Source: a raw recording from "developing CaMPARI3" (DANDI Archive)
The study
CaMPARI is a fluorescent calcium sensor that violet light converts permanently from green to red while calcium is high. Its fluorescence also dims reversibly on binding calcium. To develop CaMPARI3, the authors expressed CaMPARI1 and candidate variants in mice with viral vectors and compared them by two-photon imaging of living visual cortex.

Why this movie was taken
It is one of many recordings for comparing variants. Mouse phpV8-4 received variant 8 by retro-orbital injection of a PHP.N-capsid virus; depth 90 µm by the recording's name, 950 nm, during visual stimulation (type and timing not stored). Left: fluorescence; active neurons get darker. Right: same area, fall below each pixel's 85th percentile in noise units, 1 (black) to 10 (white), so a calcium rise lights up. The clip runs 0 to 59.6 s, 150 frames, each averaging 12 raw frames (430-2229 of 9640), smoothed in time and space. The 172x172 px crop and excerpt were placed to include the clearest local dip in the authors' traces, so are not random. Faint flickering mottle is noise; movement, bleaching, stray light or vessel shadows can also show; no motion or bleaching correction. Scale not recorded; the picture may be rotated or mirrored.

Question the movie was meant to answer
Does this variant's fluorescence change in the visual cortex during the recording, and if so where and when?

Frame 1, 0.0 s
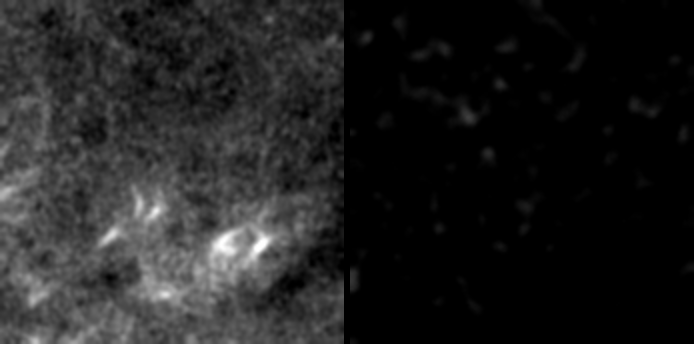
This is superficial visual cortex in a living mouse, where axons, dendrites and scattered cell bodies form a dense mesh. Neurons that took up the PHP.N virus make variant 8, a CaMPARI-type protein. When a neuron spikes, voltage-gated channels let calcium in; calcium binds the sensor's calmodulin part and its green fluorescence dims, then recovers as pumps and exchangers clear the calcium. Violet light during high calcium would make a permanent red record, but here the question is the reversible dimming: does it follow activity during visual stimulation, and in which cells?

The sensor fills a diffuse, grainy background, probably neuropil at this depth of about 90 µm. The brightest structure, a broken ring around a darker centre, is probably a cell body with sensor in its cytoplasm and little in its nucleus, though one optical section cannot prove that. Nearby short bright streaks could be processes or parts of other somata, and the dark patches could be unlabelled cells or vessels.

At the start this tissue is near its bright, low-calcium level for the clip: the dip map is almost black, with only faint specks at noise level, and the ring-shaped cell shows no dip. That means no detectable calcium rise here, not proven silence.

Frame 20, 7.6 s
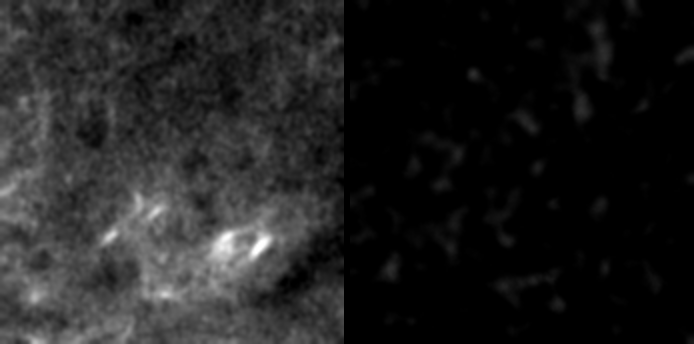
The labelled neurons show no calcium rise that can be told from noise through these first 7.6 s, although the field is already losing a little light. The ring-shaped cell keeps its bright rim and shows no dip. The short streaks away from it fade by about 3% between 2 and 7 s, while the field as a whole falls by about 1%. So gradual a loss in many structures at once fits early bleaching or settling of the tissue better than spiking in one neuron. Faint dips in the surrounding neuropil appear in different places each time, and none grows or holds its position as a calcium rise within one cell or process should.

Such quiet is plausible: in other recordings, many superficial visual cortex neurons fire sparsely and respond only to particular stimuli. Pumps and exchangers probably hold calcium low enough that little sensor binds it. Isolated spikes could still be missed, because a small dimming would be hard to separate from noise, and without stimulus timing this quiet cannot be called a failure to respond.

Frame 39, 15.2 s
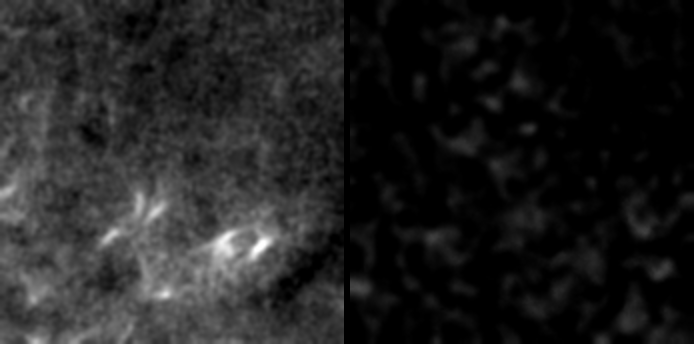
The tissue dims briefly as a whole and recovers, without a calcium rise in any one cell. From about 8.8 to 10.8 s weak dips spread through the neuropil, the average fluorescence falls by about 1%, and by 12–13.6 s most of it has returned. The dip is clearest in neuropil between the ring-shaped cell and the far side of the field. Shared synaptic input could load many axons and dendrites with a little calcium, and in other work neuropil signals in mouse visual cortex are coherent over at least 200 µm (PMC5519560). However, GFP, which does not report activity, also dims in this cortex when gratings appear, probably because blood absorbs light (PMC12119086), so this dimming cannot be assigned to calcium.

The ring-shaped cell dims no more than about 2% and keeps its rim. A second, similar field-wide dimming begins at about 14.4 s and continues to 15.2 s, with weak dips around the cell and beside the dark zone. Weak synaptic activity or single spikes could be hidden within these shared changes, especially in neuropil, where many processes share each pixel.

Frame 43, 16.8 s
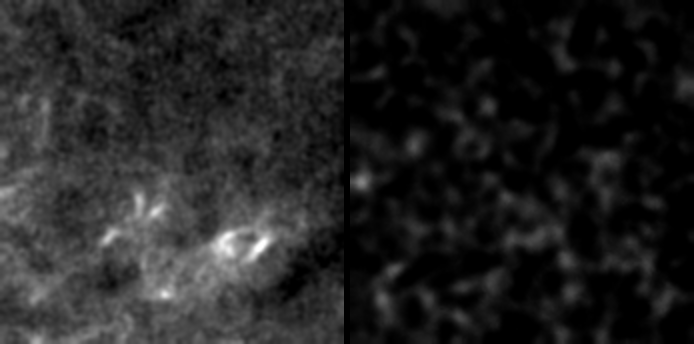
The tissue dims as a whole, more strongly than before, but this is not a calcium rise in one cell. Weak dips spread from about 16.0 s, and by 16.8 s they cover about three times as much of the field; the average fluorescence is then nearly 2% below its level at 13.6 s. Even the dark zone, which holds little sensor, loses nearly 3%. Shared neuropil calcium could contribute, including through out-of-focus light, but a change in blood absorption or stray light would reach a sensor-poor zone just as easily. The tissue does not measurably shift sideways.

One structure goes further. The bright process at the edge of the field far from the ring-shaped cell dims by about 7% at 16.8 s, two to three times the loss around it, and the dip holds its place as it strengthens. Calcium entering that process could dim variant 8 this way. However, the process also changes from a compact streak to a longer, thinner line, so a different part of it may lie in the optical section. The ring-shaped cell keeps its bright rim and shows no cell-shaped dip.

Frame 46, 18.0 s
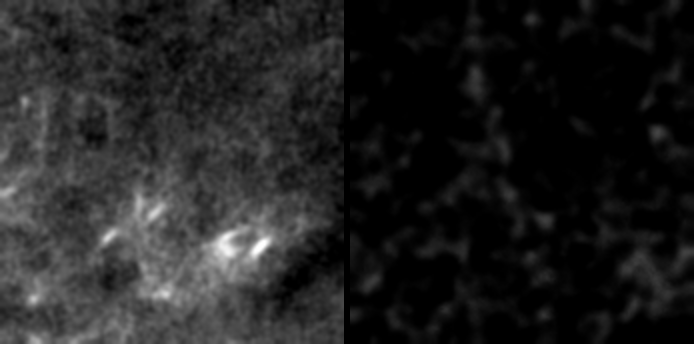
The shared dimming reaches its low point and reverses, and the tissue returns to its earlier brightness. Average fluorescence is lowest at about 17.2 s and recovers over the next second, while the neuropil dips fade; the dark zone recovers less. The dip at the process on the field's edge is still present at 17.2 s, then weakens and is almost gone by 18.0 s. Pumps and exchangers clearing a small calcium load could give such a recovery, but so could a brief change in blood volume or stray light, because sensor-poor and sensor-rich tissue dimmed together. The edge process also shortens again toward its earlier compact streak, which weakens the calcium reading there without excluding it.

A dark, rounded patch in the neuropil gains a clearer, faint rim, perhaps a dimly labelled cell body with a sensor-poor nucleus coming into focus. The ring-shaped cell keeps its two bright sides while the rim between them thins, with no cell-shaped dip. Faint dips persist in the dark zone beside it.

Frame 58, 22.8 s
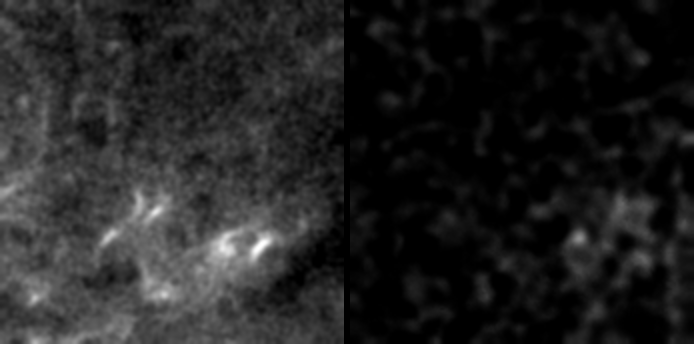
The ring-shaped cell and the neuropil around it may be starting a local calcium rise, the best candidate so far. The soma dims gradually from about 20 s, then faster: by 22.8 s it is about 4–5% below its bright level, while tissue away from it is down by only about 1%. The side away from the dark zone loses most, and a patch of neuropil beside the cell dims with it. If calcium is entering, variant 8 is binding it in the soma and in nearby axons or dendrites, as spiking or clustered synaptic input could cause; which came first cannot be told.

A briefer dip at the inner margin of the dark-zone side peaked near 19.6 s and mostly faded by 20.4 s. The rim changed shape around then, so a focus change could explain that one.

The later dimming comes with little measurable sideways shift or blur, so movement within the section is a poor explanation for it. It is not unique to the cell, however: one streaky process away from it also dims by about 4% at 21.6–22.4 s. Slow shading by a vessel above this region remains a rival.

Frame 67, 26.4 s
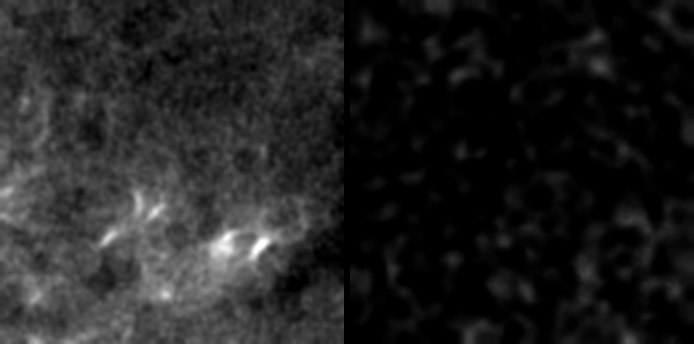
The candidate calcium rise at the ring-shaped cell reaches its peak and clears from the soma. At 23.6 s the whole soma is about 6% below its bright level and its side away from the dark zone about 8%, against about 1% for tissue away from it. For comparison, in other mice CaMPARI1 dimmed by a median of about 10% at the peak of visual responses (PMC9871923), so a modest burst of spikes could produce this. The soma recovers within about 2 s, by 25.6 s. Purified CaMPARI1 releases calcium with a rate near 0.29 per second, a half-time of about 2.4 s (PMC6202339), so a calcium signal this brief would need variant 8 to let go somewhat faster, or need another cause.

The cell fades without measurable blur or more than a slight shift at the peak, and the streaky processes show no matching dip, so a change in calcium or in local light fits better than sideways movement. The section does sharpen slightly at 25.2–25.6 s, when small dark rounded patches, perhaps unlabelled somata, stand out; a depth change could therefore add to the recovery.

The adjoining neuropil on the side toward the dark zone does not recover with the soma: it stays 4–5% dim through 26.4 s. Lasting synaptic input or a vessel's shadow could hold it down.

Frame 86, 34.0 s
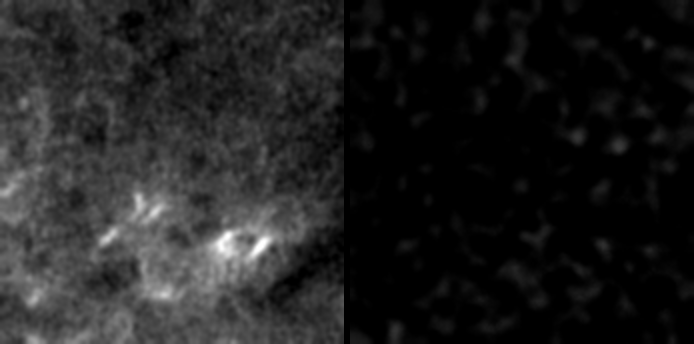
The neuropil between the ring-shaped cell and the dark zone stays dim for most of this interval and recovers only at about 34 s. It remains about 3–5% below its bright level from 26.8 s to 32.8 s, with dips that change shape from one moment to the next, and then brightens within about 1–2 s. The soma itself is near its pre-event level: its side away from the dark zone is back to full brightness at about 27 s and dims briefly again, by about 4%, at 32 s. The opposite side dims by about 4% at 27.2 and again near 29 s. Continuing synaptic input or scattered spikes could keep some variant 8 calcium-bound in this patch.

However, the dark zone, which holds little sensor, dims alongside the neuropil, by about 4% at 28.0 s. A vessel whose volume changes slowly would shade both, and would also explain a dimming that follows the zone's border rather than one cell. The bright streaky processes farther away show no sustained dip, so whatever the cause, it is local. No strong calcium rise fills the soma.

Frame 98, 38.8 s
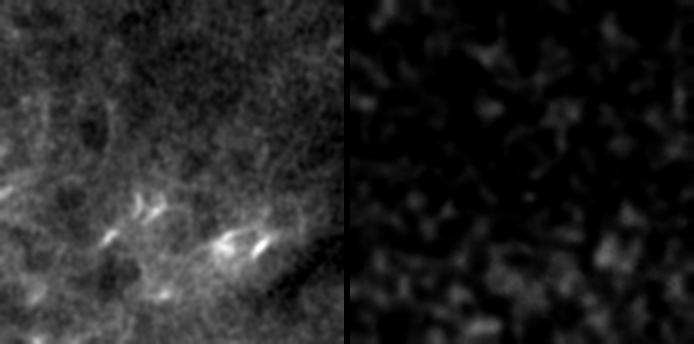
The tissue stays near its low-calcium baseline for about 4 s, then may begin a broader calcium rise at 38.8 s. Through 38.0 s, weak dips increase slightly in the neuropil but keep changing place. At 38.8 s they merge into wider patches in the neuropil around and beyond the ring-shaped cell. They are strongest over the cell's side nearest the dark zone and just outside it. Shared synaptic input or spiking could load calcium into many processes at once, so variant 8 would dim across the neuropil as well as in one soma.

That bright side of the cell still stands out, so any somatic dimming is modest. The small dark rounded patches, probably unlabelled somata or vessels, also become clearer at 38.8 s, as they did at 25.6 s, which again suggests a focal shift. The dimming has only just appeared; if it persists or grows while the cells keep their shape, the calcium reading would gain support.

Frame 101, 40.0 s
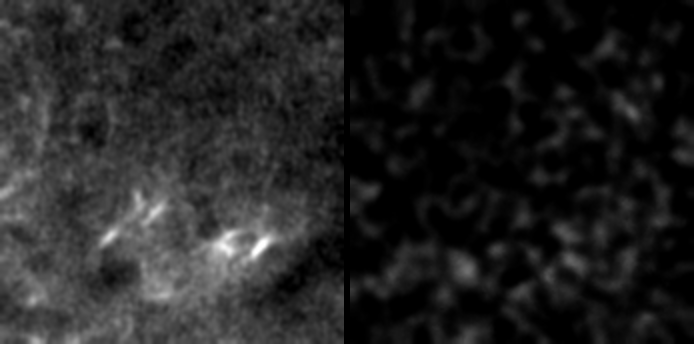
The broad dimming does build, to the deepest field-wide fall so far, then eases by 40.0 s. At 39.2–39.6 s weak dips cover nearly a fifth of the field and average fluorescence is about 1% below its level at 38.0 s. Shared synaptic input could dim variant 8 across the neuropil like this. However, the dark zone, with little sensor, falls by about 4% at the same moment, more than the average tissue. GFP, which does not report activity, shows comparable falls in visual cortex when gratings appear (PMC12119086), so a change in blood absorption explains this at least as well as calcium.

Local changes ride on it. The dip over the ring-shaped cell's side nearest the dark zone weakens by 40.0 s, and that side stays bright. Dimming begins instead on the opposite side, which is about 4–5% below its bright level by 40.0 s. A dark rounded patch in the neuropil, probably an unlabelled soma or a vessel, dims by nearly 6%. A structure with little sensor is a poor source of calcium-dependent dimming, which again favours a shared optical or vascular change, although faint synaptic calcium could still contribute.

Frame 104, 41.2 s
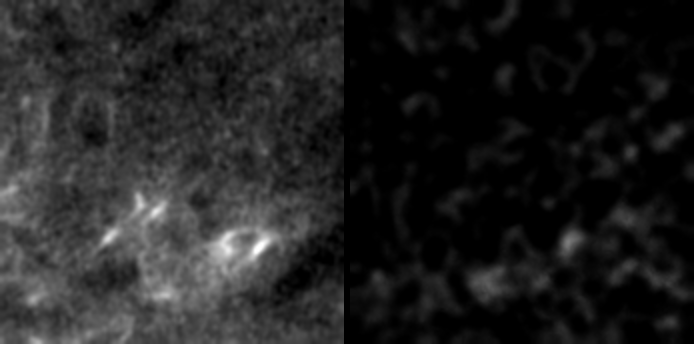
The neuropil dips around the field fade, while the ring-shaped cell's side away from the dark zone dims on its own. Two weak spots there at 40.4 s become a single stronger dip by 40.8 s, which holds its place through 41.2 s. That side is then nearly 7% below its bright level and the soma as a whole about 4%, while tissue away from it is down by about 1%. Calcium entering one part of the cytoplasm, or an overlapping process, could make variant 8 dim in such a compact spot; it is the same side that dimmed most at 23.6 s. A strongly spiking soma would more likely dim around its whole rim, yet the side nearest the dark zone stays bright and dims much less.

The cell neither shifts nor blurs measurably as this side fades, so sideways movement is not a good explanation. A small change in depth that carries this part of the soma out of the section remains possible, because depth was not recorded. The dip on the dark patch moves to its margin as that patch widens.

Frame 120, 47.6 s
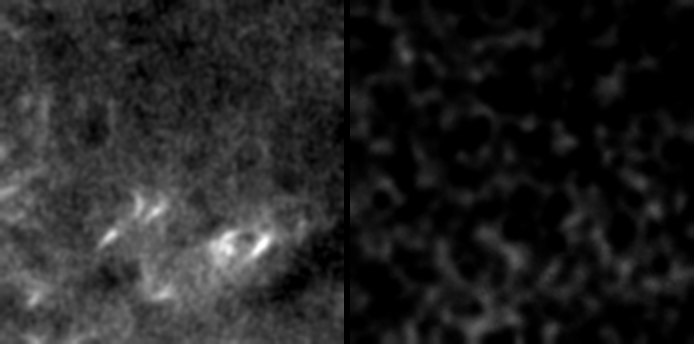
The dip on the ring-shaped cell's side away from the dark zone holds through 42.4 s and is gone by 43.2 s, so it lasted about 2–3 s. Brief calcium entry into part of the soma or an overlapping process would fit its fixed place. Its end is abrupt, though: most of the brightness returns in under a second. Purified CaMPARI1 releases calcium with a half-time of about 2.4 s (PMC6202339), so unless variant 8 is much faster, part of this recovery needs another cause, such as a small depth change.

A second compact dip follows just outside the cell's dark-zone side, strongest at 43.6–44.0 s and nearly as deep relative to noise. It could be local calcium in a process beside the soma. By 46 s the field is as bright as it has been since about 34 s and the dips are few.

At 47.2–47.6 s faint dimming spreads as a mesh through much of the neuropil, and average fluorescence falls by about 1% in under 2 s, without singling out the cell or the streaky processes. Weak shared synaptic activity could do this, but so could a change in blood absorption.

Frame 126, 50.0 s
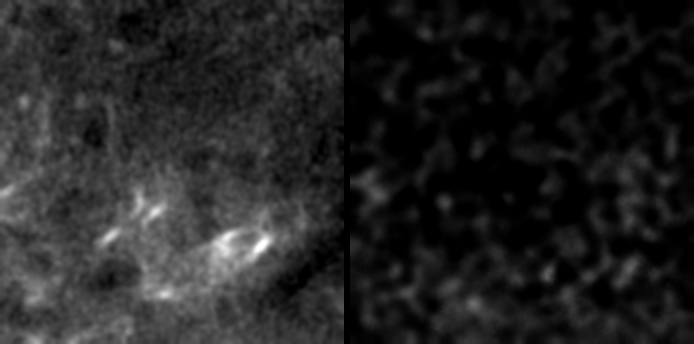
One part of the ring-shaped cell, or a process overlapping it, may have a brief calcium rise. A compact dip forms at the edge of its side nearest the dark zone by 48.0 s, peaks around 48.8 s, weakens through 49.6 s and is nearly gone there by 50.0 s. A small calcium load that binds variant 8 and is then cleared would fit this roughly 2 s course, though it is short for a slow sensor. The side away from the dark zone is near full brightness at the peak, which argues against spiking throughout the soma. That bright edge narrows slightly, and the tissue around it shows no matching shift, so a change local to the cell's edge is more likely than movement of the whole tissue.

A deeper dip appears elsewhere: the neuropil at the end of the curved process near the field's edge dims by about 7% at 49.2–49.6 s and partly recovers by 50.0 s. Local calcium in axons or dendrites is possible there too.

The mesh of neuropil dimming persists with little change in overall strength, and the dark zone shares in it. A coherent synaptic signal is possible, but the dark zone's part in it favours a vascular or optical cause.

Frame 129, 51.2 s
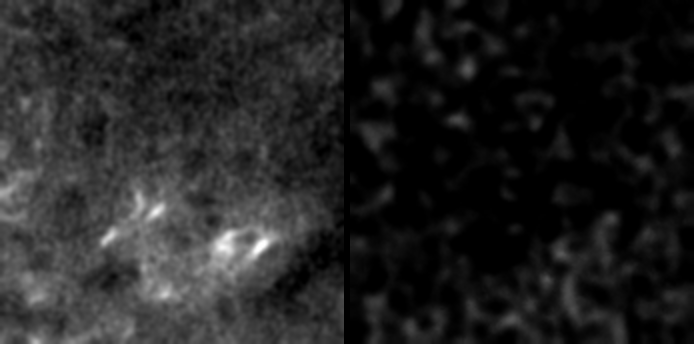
The shared neuropil dimming reaches its widest at 50.4 s and then begins to lift, so any common calcium input was brief. At 50.4 s weak dips cover about 18% of the field, against 12% by 51.2 s; the dark zone again dims with the rest, which leaves a vascular or optical cause at least as likely. The dip just outside the ring-shaped cell's dark-zone side fades by 50.8 s.

In the neuropil beside the cell, one spot present since 50.0 s holds its place and weakens by 51.2 s, while a neighbouring one strengthens by 50.8 s and then lengthens. Together this patch loses about 5% at 50.8 s, as much as the compact dips on the cell. Brief calcium entry into individual axons or dendrites could dim variant 8 this way.

At 51.2 s weak dips also appear at the margins of both bright sides of the soma. The bright sides themselves persist and the rim between them opens, and the tissue lies very slightly displaced at this moment, so these probably mark fluorescence lost at the cell's edges. The streaky processes stay near baseline, so strong spiking is not evident here.

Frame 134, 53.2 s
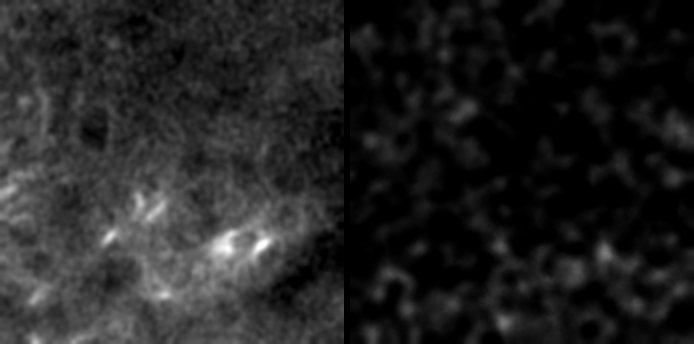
The side of the ring-shaped cell nearest the dark zone, or a process overlapping it, may be having another small calcium rise. Weak dips appear at 51.6–52.0 s near both bright sides and in the neuropil just beyond the cell. Most then fade, but one at the inner margin of the dark-zone side strengthens by about 52.4 s and holds its place through 53.2 s. It has outlasted the flicker around it, as expected if a little calcium stays bound to variant 8 there. The same side had a brief dip near 48.8 s, so this may be a repeat, but both bright sides persist and no dimming fills the soma.

Movement remains a serious rival: by 52.8 s the rim opens, the streaky processes become thinner or shorter, and a dark rounded patch sharpens. A faint mesh of neuropil dips also returns then, too weak and scattered to show a shared response.

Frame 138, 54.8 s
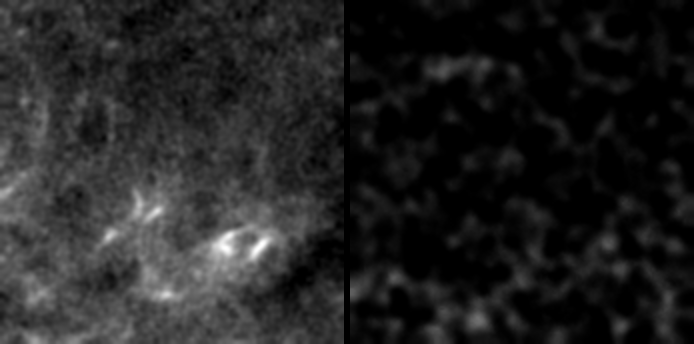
The small candidate calcium rise on the ring-shaped cell ends. The dip at its dark-zone side persists at 53.6 s, weakens by 54.0 s and is close to flicker level at its margin by 54.8 s, giving a course of about 2 s, like the dip near 48.8 s. Calcium clearance and release from variant 8 could explain the recovery. However, the rim changes over the same frames from two bright sides to a nearly closed ring, so fluorescence may simply have moved back into this spot; the resemblance of the two dips does not establish repeated activity.

The deepest dip of this interval lies away from the cell. The neuropil at the end of the curved process near the field's edge dims by 8–9% at 54.4 s, after starting at about 53.2 s, and begins to recover by 54.8 s. The same spot dimmed a few seconds earlier, so recurring calcium entry into an axon or dendrite is possible. However, the curved process also becomes clearer by 54.8 s, so light may have moved out of its margin instead. A weaker dip, far from the cell, appears by 54.4 s and lengthens by 54.8 s.

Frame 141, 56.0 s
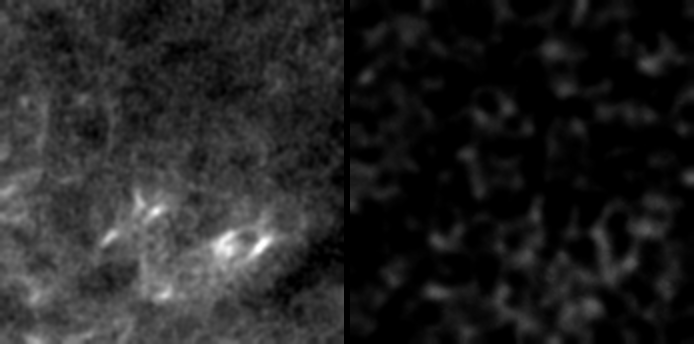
Weak dimming returns at the ring-shaped cell's dark-zone side, without dimming the soma as a whole any further. A compact dip over that side is present at 55.2 s, which could be a little calcium binding variant 8. By 56.0 s, however, it has become a V-shaped outline along both margins of that bright side, which stays bright between them. Calcium in the cytoplasm should dim the side itself, so this pattern fits fluorescence lost from the edges as the cell sharpens or moves by a fraction of its rim's width. A thin extension beside the cell also becomes clearer.

In the neuropil beyond that side, one weak dip holds its place from 55.2 s and broadens by 56.0 s, when this patch is about 4% below its bright level, perhaps from local synaptic calcium in axons or dendrites. One streaky process away from the cell is similarly dim, by 4–5% at 55.6 s. The deep dip by the curved process recovers by 55.6 s, and the elongated dip far from the cell fades from view. These changes do not keep time with one another, so no coordinated response appears.

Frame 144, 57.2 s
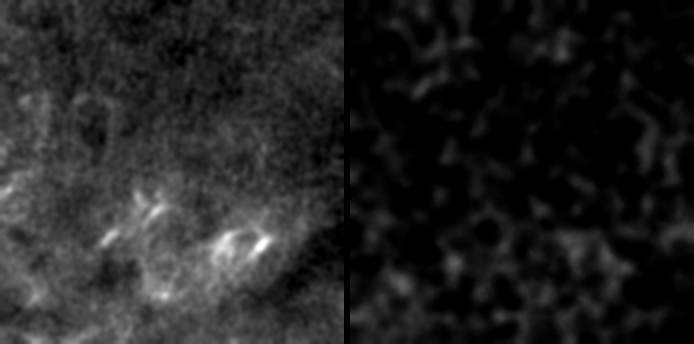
The ring-shaped cell dims over more of its soma than in the recent events. The V-shaped outline around its dark-zone side loosens after 56.4 s, leaving a dip along that side's inner and lower margins. At 56.8 s a second dip appears over the opposite side, and by 57.2 s that side is about 5% below its bright level and the whole soma about 4%, against 1.5% for tissue away from it. Calcium rising through the cytoplasm could bind variant 8 on both sides, which fits spiking better than the earlier single-spot dips did.

The cell neither shifts nor blurs measurably at 57.2 s, which favours real dimming over sideways movement. The change is still small, and the upper rim becomes more continuous while a dark rounded patch gains a clearer faint outline, so a slight change in depth is not excluded.

The neuropil dip beyond the dark-zone side fades from 56.4 s, so any synaptic calcium there was brief. Faint dips elsewhere form a changing mesh, without a coordinated response. Whether the soma's dimming lasts while its shape stays constant would be the useful test.

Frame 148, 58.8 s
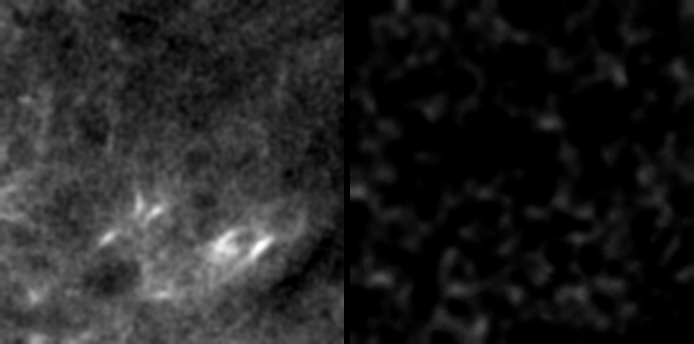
The possible calcium rise across both sides of the ring-shaped cell does not last, so this interval gives no support for spiking throughout the soma. The dip over the side away from the dark zone shrinks by 57.6 s and is only a faint remnant by 58.4 s, while that side regains brightness. The dip at the dark-zone side's lower margin fades more slowly, through 58.4 s, and is near flicker level by 58.8 s. Variant 8 releasing calcium as pumps clear a small load could explain this recovery.

However, the cell's shape also changes: the upper rim opens, leaving two bright sides. Elsewhere the faint outline around a dark rounded patch disappears while another dark patch widens, so the tissue probably moved through the optical section again.

In the neuropil just outside the cell, one dip strengthens by 58.0 s, holds its place and weakens by 58.8 s. It could be brief local synaptic calcium, but the surrounding mesh only fades and rearranges, with no coordinated response.

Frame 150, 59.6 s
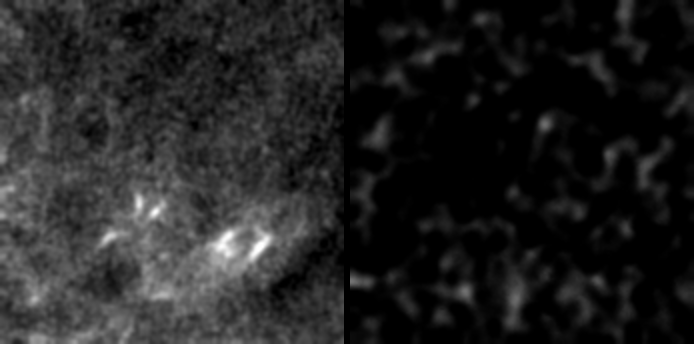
The tissue brightens as the clip ends, which ends the recent dimming of the ring-shaped cell. By 59.6 s its soma is only about 1% below its bright level and keeps both bright sides, with only faint dips at its edges. The short bright streak beside the large dark rounded patch does the opposite: it dims from about 4% to 5% below its bright level between 58.8 and 59.6 s, and its dip strengthens and lengthens. Calcium binding variant 8 in a process could cause this. However, the dip extends beyond the streak, dips also follow the dark patch's margin, and the last moment is noisier than the rest, so this is weak evidence. Its recovery is not recorded.

Over the whole clip, the best candidate remains the soma-wide dimming of the ring-shaped cell at about 22–25 s, with smaller dips on its side away from the dark zone near 41 and 57 s. These three came with little measurable shift or blur, so they are probably real changes in light from the cell. That light could still change through depth or blood absorption, so a calcium response is plausible but not established. Without stimulus times, the excerpt also cannot show a failure to respond.

